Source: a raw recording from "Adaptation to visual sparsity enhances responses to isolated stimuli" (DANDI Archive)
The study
The authors image genetically targeted neurons of the motion-vision pathways in the optic lobe of living, head-fixed flies viewing light and dark patterns, and ask how these neurons adapt to stimulus sparsity, that is, whether contrast changes are rare and isolated or dense.

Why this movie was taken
It is one of many recordings from several cell types, not chosen for what it shows, and may be uneventful. A subset of direction-selective T4/T5 neurons (SPARC labelling, R59E08 and R42F06 drivers) expresses GCaMP6f, brighter when calcium rises. Female, 2-7 days old; one two-photon plane. Top panel: fluorescence, background-subtracted in each frame. Bottom panel: difference from each pixel's clip median (grey none, white brighter, black dimmer), more smoothed. First minute of 17 min: 195 frames, each averaging 4 raw frames, about 0.31 s apart at the stated 13 frames/s (the file also carries a conflicting rate of 3). Stimulus identity and times are not recorded; scale unknown; picture may be rotated or mirrored. Speckle is photon noise; paired black and white edges may be tissue motion, faint stripes stray stimulus light. Bleaching and motion were not further corrected.

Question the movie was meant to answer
Do the labelled T4/T5 neurons change their calcium during visual stimulation, and where and when in the plane?

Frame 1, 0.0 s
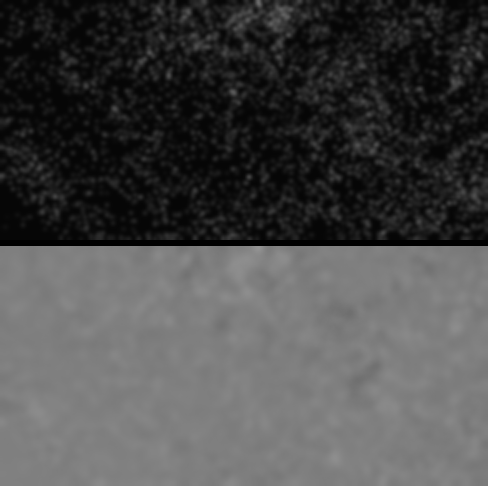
T4 and T5 neurons are where the fly's visual system first computes the direction of motion. From other work, T4 dendrites in the medulla combine inputs reporting brightness increases at neighbouring points, while T5 dendrites in the lobula do the same for decreases. Differences in the timing and sign of these inputs make each cell respond best to one of four directions. Its axon carries that signal to the matching lobula plate layer, where wide-field neurons pool it. SPARC labels only a random subset of cells, so GCaMP6f should reveal local calcium rises as a stimulus crosses each cell's small receptive field. The study asks how such responses depend on whether contrast changes are rare or dense.

At the start the labelled neurites appear to be near rest. GCaMP6f is dim in low calcium, and here it gives only weak, diffuse patches, the strongest at one edge of the plane and a broader one nearby, with no resolvable single cells. These are probably neuropil with more labelled processes, but the layer cannot be identified. The difference map is almost uniform, so calcium lies close to its typical level for this minute. Its small light and dark patches are within what photon noise or slight tissue movement could produce, so no response can be claimed yet.

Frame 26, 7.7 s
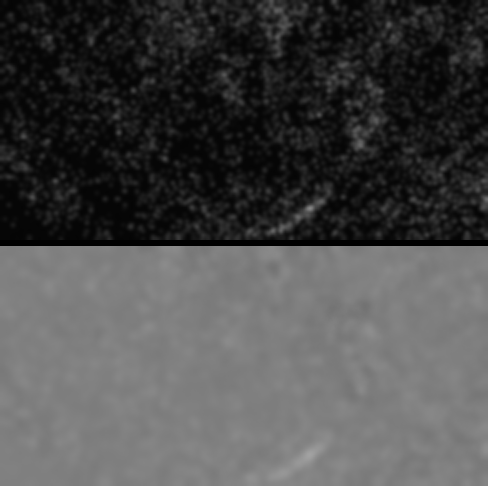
The labelled T4/T5 processes now give brief, local brightenings rather than a rise across the plane, as expected if a few cells are driven at a time, but none can yet be called a visual response. A compact cluster within the broad neuropil patch brightens slightly at about 2.5 s, fades by 5.2 s and returns about as strongly at 6.8 s. GCaMP6f decays within a second or so, so this could be a short calcium rise in a few terminals or dendrites. However, the patch also alternates between compact and diffuse, which suggests that the brain is moving slightly in depth.

By 7.7 s a thin, slightly curved process stands out near the plane's edge, having been undetectable at 7.4 s. Its shape suggests a single neurite, perhaps filling with calcium along its length. At rest it is too dim to leave a dark partner in the difference map, so its moving into the plane cannot be excluded from this one frame. Most other labelled neuropil stays close to its typical level.

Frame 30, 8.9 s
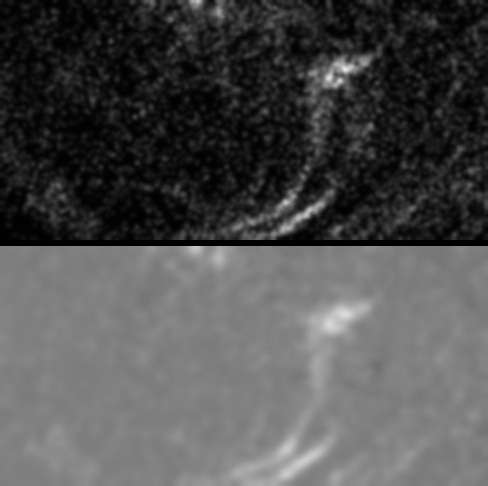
Several labelled T4/T5 cells now appear to raise their calcium within about a second, much the strongest activity so far. The process seen at 7.7 s brightens and holds its position. By 8.0 s a second, hooked neurite and a separate diffuse patch across the plane light up, then both fade by 8.9 s. Meanwhile a compact arbor brightens steadily, and a neurite leading toward it becomes traceable, probably one cell's branched ending and its fibre. Two small spots also appear at the opposite edge by 8.9 s.

These staggered rises and falls suggest cells being driven in turn, as when a stimulus crosses different receptive fields, although no simple sweep is visible. The arbor brightens before its neurite is clear, but this does not give signal direction, because voltage spreads far faster than these frames. The structures keep their positions while each brightens and fades on its own schedule, which favours calcium over a jump of the tissue. A tilt in depth could still contribute, and without stimulus times a visual cause remains inferred.

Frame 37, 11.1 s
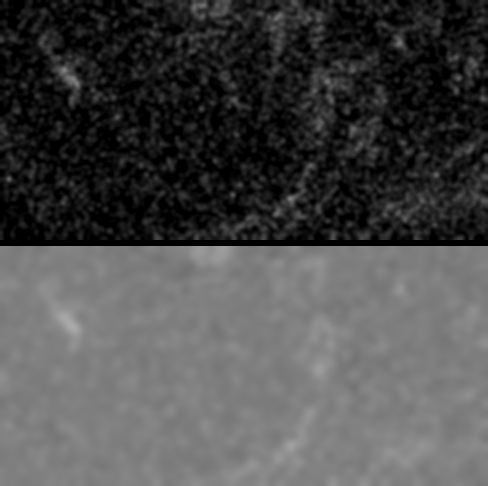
The driven T4/T5 cells are returning to rest in sequence, as expected when excitation ends and calcium is pumped out and buffered. The arbor and its fibre stay bright until about 9.5 s. The neighbouring parallel neurite dims first, clearly by 9.8 s, while the fibre is still easy to trace. The arbor then shrinks to a small core and is almost gone by 11.1 s, leaving only a trace of the fibre. This decay of a little over a second fits GCaMP6f after a short calcium rise, and the different timing suggests the two neurites belong to separately driven cells.

The arbor's outer branch fades before its core, while the fibre outlasts both. Calcium may clear unevenly, but a slight change of depth could also do this, since the outline shifts as it dims.

At 11.1 s a short process brightens across the plane, with no trace just before. It may be another cell's response starting, but one frame cannot exclude its moving into focus.

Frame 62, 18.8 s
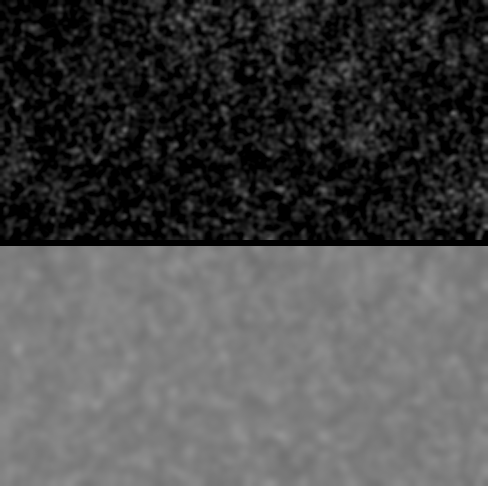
A branched T4/T5 process responds briefly, others then brighten together around 12.3 s, and the plane settles close to rest. The short process seen at 11.1 s becomes a bright, beaded strip by 11.4 s and loses half its signal in about 0.4 s, much as GCaMP6f does in other fly nerve terminals (PMC4846379). This was therefore a real calcium rise rather than a process drifting into view. By 12.0 s the hooked neurite and diffuse patch of 8.0 s brighten again, with a strong spot at the plane's edge.

At 12.3 s beaded branches at that edge, two short parallel bars and a patch farther along join in. A stimulus driving several cells at once could produce this. The bars are straight, as a jerk during line scanning could make them, but they hold position and decay over about a second, so calcium is more likely.

An oblique neurite elsewhere then brightens with a separate, intense spot; both peak at 14.2 s and mostly fade by 16.3 s, probably responses in other cells. By 18.8 s only weak neuropil remains, so no sustained activity is evident.

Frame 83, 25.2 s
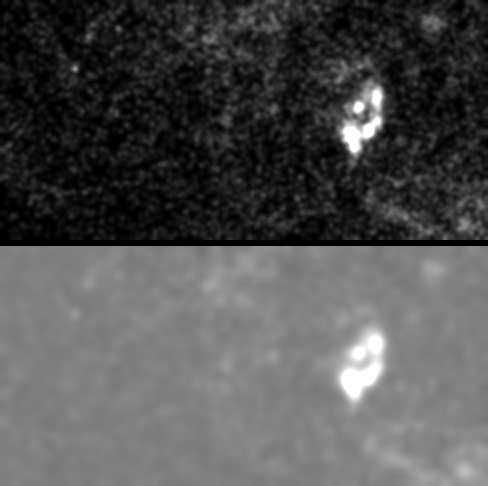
At least one labelled T4/T5 cell now raises its calcium strongly, ending about eight seconds of near rest. Activity resumes weakly elsewhere first: from 24.3 s patches near one edge and a fine process brighten slightly. The broad neuropil patch is still at its resting level at 24.9 s, yet by 25.2 s a compact arbor within it is the brightest structure so far, so the rise took at most about 0.3 s. Its signal sits in a loop of beads, as expected where voltage-gated channels admit calcium into varicosities or small branches. It could be an axon terminal or a dendritic tuft, and the beads may belong to more than one cell.

The faint patch occupied this site beforehand, so it probably included this arbor at rest, not just general neuropil as first suggested. That favours calcium over the arbor moving into focus. Weaker signals in an oblique neurite and spots elsewhere could reflect milder drive of other cells or a slight depth shift. A visual trigger is likely but unproven.

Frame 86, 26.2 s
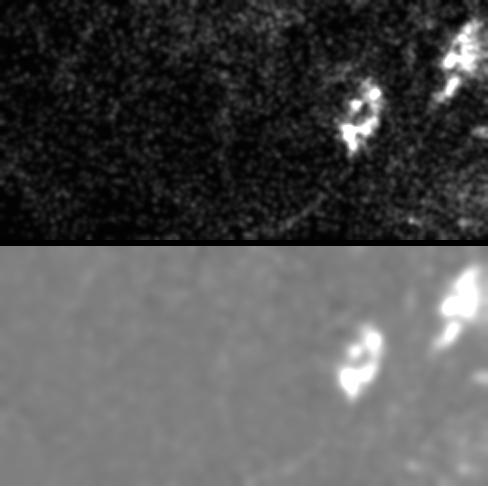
A second labelled T4/T5 arbor has switched on beside the first, so excitation now reaches at least two sites about a second apart. It is barely detectable at 25.8 s and bright by 26.2 s, with a short tapering process at its lower end, consistent with rapid calcium entry through voltage-gated channels. The first arbor keeps its beads and outline throughout, which makes a large shift of the whole plane unlikely, though local tilt near the edge remains possible.

The first arbor declines only slightly over this second. Because GCaMP6f would normally have lost much of its signal after one brief influx, its cell is probably still being driven. Two faint neurites, one curving in from each side, point toward its base at 25.8 s, although a gap remains. Both could belong to this cell: a T4 has a cell body fibre and a separate axon that meet near its dendrite (PMC6797552), so the arbor may be dendritic. A stimulus reaching neighbouring receptive fields in turn would explain the delay, but two sites cannot establish its direction.

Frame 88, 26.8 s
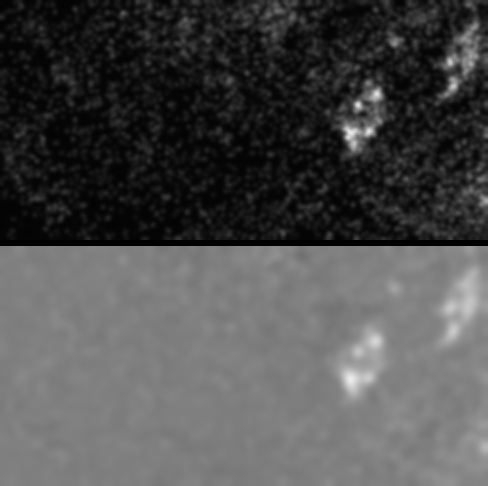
Both T4/T5 arbors are now losing calcium together, so excitation has probably ended or weakened at both sites. Between 26.2 and 26.8 s each drops from clipped brightness to a moderate signal, although the first had been bright for about a second and the second only briefly. A fall that follows the end of input, rather than a fixed time after onset, fits the earlier idea that the first cell was being driven throughout. Each loses about half its signal in roughly half a second, close to the 0.4 s reported for GCaMP6f in fly nerve terminals (PMC4846379), so extrusion and buffering may be faster than the sensor can follow.

Both arbors keep their outlines while dimming, the first with its loop of beads, as expected of calcium clearing in place. The faint neurites and nearby spots are largely lost as well. A small depth shift may add to the decline but need not explain it. Neither arbor is back to rest yet.

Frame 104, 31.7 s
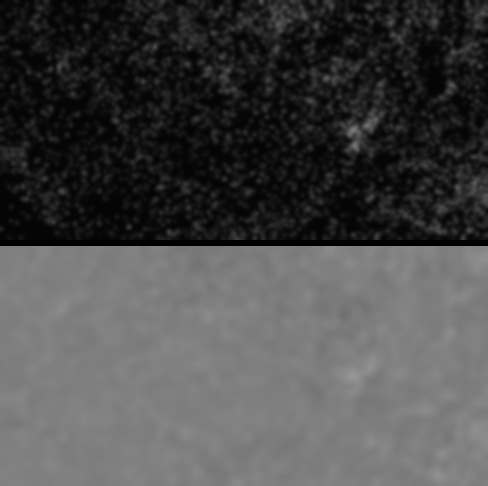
Both T4/T5 arbors have returned close to rest, with a fast fall followed, in the first arbor, by a slow tail. Most of the drop is over by 27.7 s, as expected once calcium entry stops and pumps and buffers take over. The second arbor is barely detectable by 28.3 s, while the first keeps a weak outline, and its lower part is still faintly visible at 31.7 s. Its bead pattern at 28.3 s matches the one at its brightest, so the arbor stayed in focus during the steep decline. This makes falling calcium the better explanation there and weakens the depth-shift alternative.

The tail outlasts what GCaMP6f decay alone should give. Slowly cleared residual calcium or weak continued input could sustain it, but a small dark patch beside the arbor in the difference map suggests that resting fluorescence has also shifted slightly. No new response is evident elsewhere.

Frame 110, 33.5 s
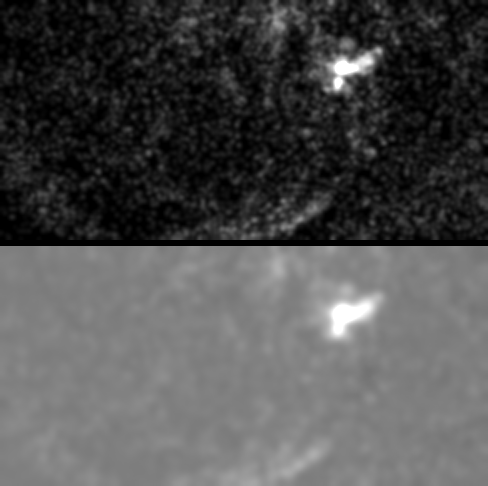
The T4/T5 arbor that was active at 8-10 s raises its calcium steeply again, together with the same curved fibre. At 32.6 s the curved strip near one edge, patches at the opposite edge and the faint oblique arbor all become visible within one frame. The strip lies where the curved neurite brightened at 7.7 s, so it is probably that neurite, or a bundle containing it, excited again. Such widespread onset could come from a depth shift, but the loop active at 25-26 s shows no matching change beside it, and shared drive of several cells explains the repeat better.

The arbor then stays in place, becomes slightly more compact by 33.2 s and turns brilliant and branched by 33.5 s. The strip and patches hold position meanwhile, so this is calcium entering an arbor already in the plane. An increase within about 0.3 s fits GCaMP6f during strong depolarisation. The remnant of the earlier loop stays faint, so the strongest drive is local; a visual trigger is still inferred.

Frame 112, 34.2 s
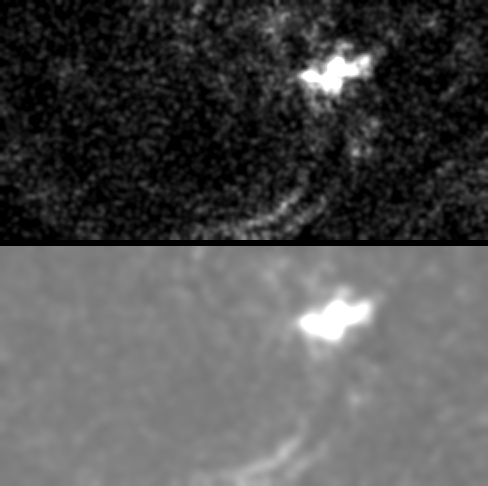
The T4/T5 arbor is still gaining calcium, and the rise now involves more of its branches. By 33.8 s a process on the side opposite the original branch has lit up, and by 34.2 s it is thicker, joined to the core. Depolarisation should cross so small an arbor within milliseconds, so the delay probably reflects branches gathering calcium at different rates, or a neighbouring cell being recruited. Clipped brightness also makes an arbor seem to grow as its dimmer branches pass the display limit. High signal over three successive frames suggests continuing drive rather than one brief influx.

Meanwhile the curved strip resolves into two parallel lines, the inner strengthening to 34.2 s with the arbor as the outer begins to fade. They lie where two parallel neurites brightened at 8.6-9.5 s, the inner of which then led up to this arbor. They are therefore probably fibres of separate cells carrying their own calcium signals, the inner one the arbor's own. Slight tilt may add to the change. Faint spots between strip and arbor remain too weak to interpret.

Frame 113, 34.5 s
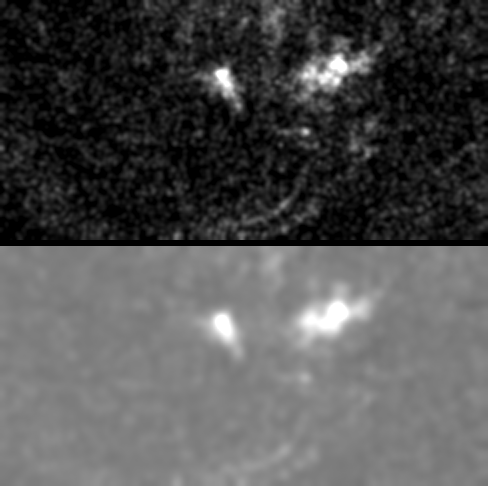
Activity now passes to a second site: a separate T4/T5 process switches on as the first arbor begins to lose calcium. The new process, undetectable at 34.2 s, is bright at 34.5 s, with a compact head and a tapering tail, probably a terminal or dendritic tuft with its fibre. No link to the arbor is visible, so it is probably a different cell. A stimulus moving between receptive fields could explain this handover, since the neuropils holding T4/T5 cells are known to be arranged retinotopically (PMC12724164), but one pair of sites cannot show its direction.

The first arbor stays in place while its side branches drop from clipped to moderate signal and its core resolves into bead-like spots, one still clipped. Calcium entry has therefore probably slackened. Both curved lines fade with it, as expected if the inner one is its fibre. A small spot with a faint trail appears between the two sites, exactly where the brighter of the two bars lit up at 12.3 s. A structure that returns at the same place is probably a real neurite responding again, more weakly, so a depth shift is not needed to explain it.

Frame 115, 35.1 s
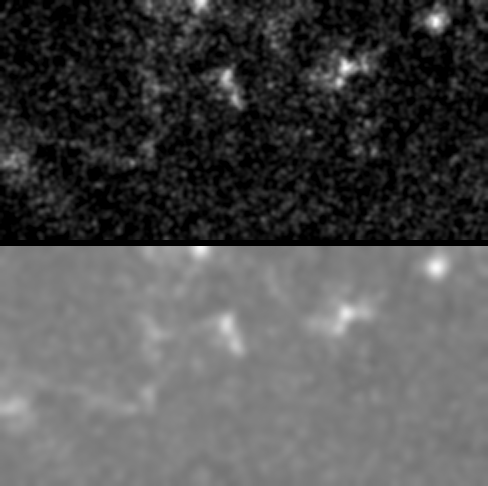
The two T4/T5 sites now lose calcium one after the other, which supports the view that they belong to separately driven cells. The first arbor falls steeply by 34.8 s, while the second process keeps a clipped head, then drops to a moderate signal by 35.1 s. Its strong signal lasts only about half a second, so its input was probably briefer. The tail stays visible as the head dims, but clipping prevents comparing their decay rates. Both keep their positions, as expected of calcium clearing in place.

Meanwhile a round spot beyond the first arbor appears at 34.8 s and brightens by 35.1 s, at the site of the intense spot of 14.2 s, and another at the plane's edge brightens where spots lit at 9-12 s. Both are probably varicosities or fibres cut crosswise, excited again. A hooked neurite and a patch at its outer end, different from the hook of 8.0 s, also switch on at 34.8 s. The hook breaks into faint fragments while the patch dims slowly in place, so a brief response is more likely than tissue tilting through focus.

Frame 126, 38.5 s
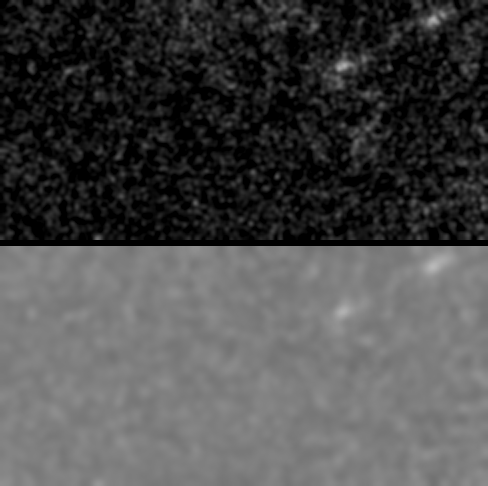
Most of the T4/T5 activity is ending, but one small site is driven again. The second process fades over about a second and is nearly lost by 35.7 s, as the hooked neurite and edge patch also dim. They decline gradually and at different rates, so calcium clearance explains this better than a depth shift. At 35.7 s the strip that responded at 11.4 s shows a brief, weak rise. The first arbor instead fades unevenly over about three seconds, leaving a weak core at 38.5 s. That outlasts the usual GCaMP6f decay, so residual calcium or weak continued input probably sustains it.

The round spot beyond it dims by 36.0 s, brightens strongly again to a peak at 36.9 s, rises once more at 37.8 s and then weakens. The arbor flickers only slightly and is already falling at 36.9 s, so renewed calcium entry into a separate varicosity or cross-cut fibre is likely. The spot's small size and changing outline mean that local movement through focus could still mimic this. The rest of the plane stays close to its typical level.

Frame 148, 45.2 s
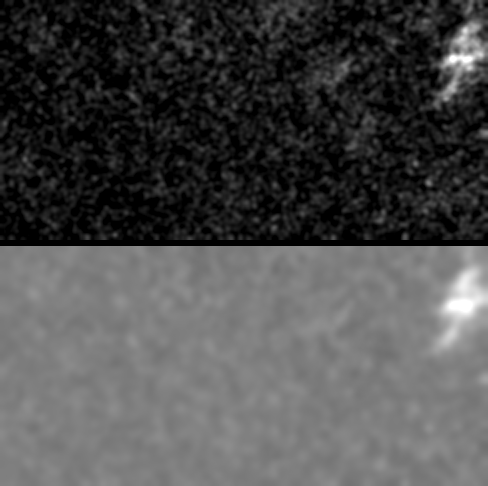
The T4/T5 arbor at the plane's edge that responded at 26.2 s is strongly excited again, after about five seconds in which the plane stayed near rest. It shows no trace at 44.6 s, is faint at 44.9 s and is partly clipped by 45.2 s, so its calcium rose within about 0.6 s. Its meshwork narrows into the same tapering process as before, as expected of a branched terminal or dendrite with its fibre. The matching shape makes renewed calcium entry more likely than new tissue moving into focus, and the faint neuropil elsewhere hardly changes. The excitation is therefore local, but its visual cause is still inferred.

The round spot is lost by 39.7 s and gives no further response. The weak core of the arbor active at 33.5 s sinks slowly, alternating between diffuse and branched, and is still slightly above its earlier resting level at 45.2 s. Residual calcium should have cleared sooner. The same site also brightened slowly before 25 s with no strong response beforehand, so weak continued input or resting fluorescence drifting through focus is more likely.

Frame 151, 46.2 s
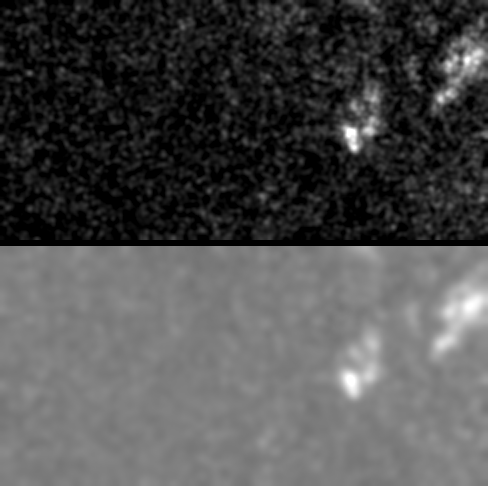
The looped T4/T5 arbor of 25.2 s, nearer the middle of the plane, is strongly excited again while the edge arbor stays active. The same two sites are therefore driven about a second apart, but in the opposite order: at 25-26 s the loop led, and now the edge arbor does. The loop is at rest at 45.5 s, shows its compact lower lobe and a faint side branch at 45.8 s, and by 46.2 s has a clipped lobe with beaded branches above. Its beads lie as they did before, and its build-up over two frames fits calcium accumulating under continuing depolarisation. Its peak is lower than at 25 s. A stimulus crossing the two receptive fields the other way could produce both the reversed order and the weaker response, but that is a guess.

The edge arbor loses its brightest bar by 45.5 s but then holds a moderate signal, so its input has probably weakened rather than stopped. Its tapering process bends and then becomes beaded, and another patch appears briefly at the plane's margin at 45.8 s, so slight tissue movement may contribute.

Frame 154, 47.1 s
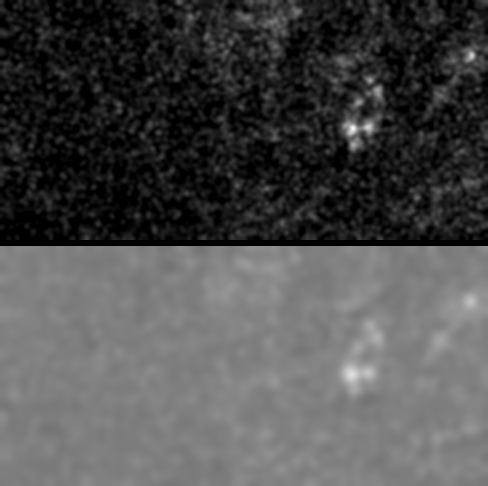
The two T4/T5 sites are now losing calcium in the order they gained it, which supports separately driven cells. The edge arbor, first to switch on, dims from 46.5 s and by 47.1 s is reduced to one bright spot and a trace of its process, so its input has probably ended. The middle arbor stays strong until 46.8 s, then drops to a moderate signal while keeping its loop of beads, as expected of calcium clearing in place.

Before fading, this arbor's lower lobe is joined at 46.5 s by a bright bridge to a neighbouring bead, and its lobe looks smaller. Calcium may have peaked at different times in its branches, but a slight tilt could also redistribute the signal. An oblique neurite visible only at 46.5 s, and diffuse neuropil that strengthens as both arbors dim, suggest some depth movement. This could exaggerate the edge arbor's loss, so its decay should not be read as a pure calcium time course.

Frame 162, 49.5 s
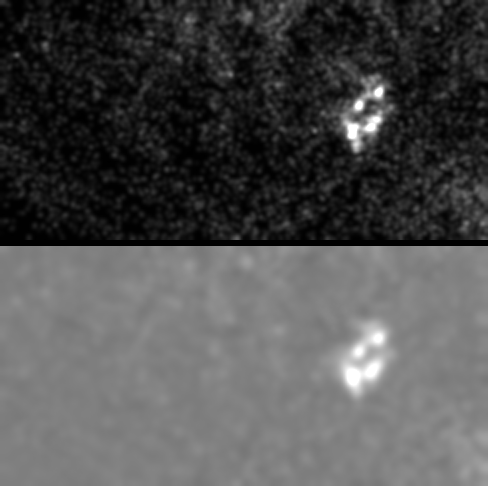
The middle T4/T5 arbor loses most of its calcium and is then strongly excited again, about three seconds after its previous rise. It dims in place by 47.4 s, is diffuse at 48.0 s, and a faint V of its lower branches is visible at 48.6 s. By 49.2 s the whole loop of beads is bright, several clipped, with the layout of 47.1 s. Renewed calcium entry is therefore the better explanation, so this cell can respond again soon after a strong response. The new peak is at least as high as the one at 46.2 s, so the recent activity has not obviously depressed it, but different stimuli at the two times would prevent reading this as a test of adaptation.

The dip is smooth and lasts about two seconds, as expected of clearance, though slight defocus may add to the blur at 48.0 s. The paired curved fibres seen near 34 s brighten during it, peak at 48.0 s and fade over the next second. Their separate timing suggests that other cells are driven between the loop's two responses. By 49.5 s the lower lobe is slightly dimmer, perhaps an early decline, while the edge arbor stays silent.

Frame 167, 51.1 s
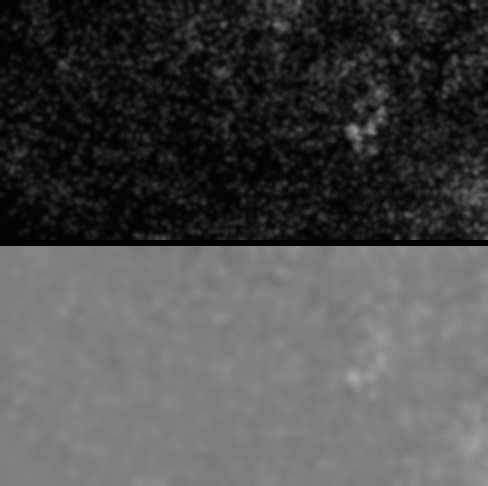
The middle T4/T5 arbor is returning toward rest after its latest response, as expected when calcium entry stops and pumps and buffers take over. Its upper beads fall first, by 49.8 s, while the lower lobe stays partly clipped until about 50.2 s. The whole loop then fades to a moderate signal at 50.5 s and a faint trace by 51.1 s. A decline spread over about 1.5 s fits GCaMP6f following cleared calcium. The beads largely keep their layout, so this fall needs no depth shift.

The lower lobe sinks slowly from 49.2 s and outlasts the upper beads. It may have reached higher calcium or be cleared more slowly, but clipping hides its true peak. One upper bead dims and partly recovers at 50.2 s, probably through noise or slight movement rather than new drive. No other labelled cell clearly responds, so this excitation remained local.

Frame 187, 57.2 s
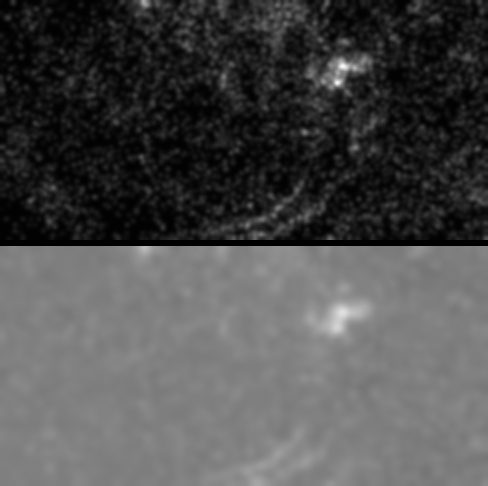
The T4/T5 arbor beside the loop, active at 9 and 34 s, is strongly excited for a third time after about five seconds in which the plane stayed near rest. Its compact, branched signal is undetectable at 56.3 s, emerges at 56.6-56.9 s and contains near-clipped beads by 57.2 s. The middle arbor stays faint, so the drive is local and probably confined here to a different cell, though its visual cause is still inferred.

The paired curved lines rise with it from 56.9 s, and a spot lights at the plane's edge, as both did in the earlier bouts. Lines and arbor build up over about a second rather than jumping together, which fits fibres filling with calcium better than tissue tilting through focus. The middle arbor's remnant looks thinner and slightly displaced, so slight movement may still add to the onset.

The middle arbor fades by 52.0 s and recovers only weakly around 55 s. The change is little above the noise, so depth movement is as likely as a small further response.

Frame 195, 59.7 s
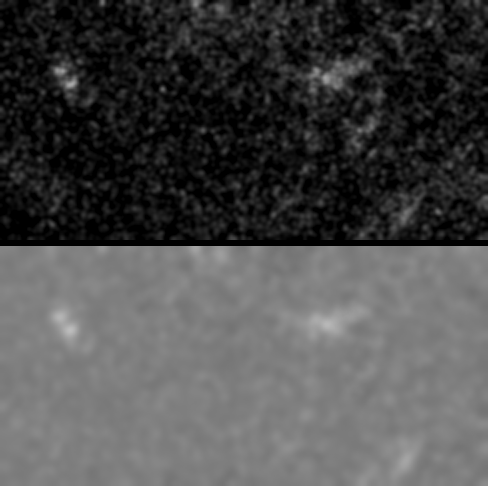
The recurrent T4/T5 arbor has been driven for about a second and is now clearing its calcium, while another cell starts to respond. The arbor strengthens until about 58.2 s, with several branches clipped, stays bright to 58.8 s and falls to a weak outline by 59.7 s. It largely keeps its branching while dimming, as expected of calcium clearing in place. Spots at the plane's edge that accompanied the earlier bouts peak at 57.8 s and then fade.

A faint thread runs from the arbor's lower side toward the inner curved line from 58.2 s, and by 58.8–59.4 s the two nearly join, along the path of the stalk that linked them at 9-10 s. The outer line fades first, whereas the inner one declines with the arbor. The inner line therefore probably includes this cell's fibre filling with calcium.

At 59.7 s a two-beaded process lights up across the plane, with no trace at 59.4 s. It lies on the strip that responded at 11.1-11.7 s, again about two seconds after the arbor's peak, so a new response is more likely than refocusing. An oblique streak near the edge brightens too, and one frame leaves its cause open.

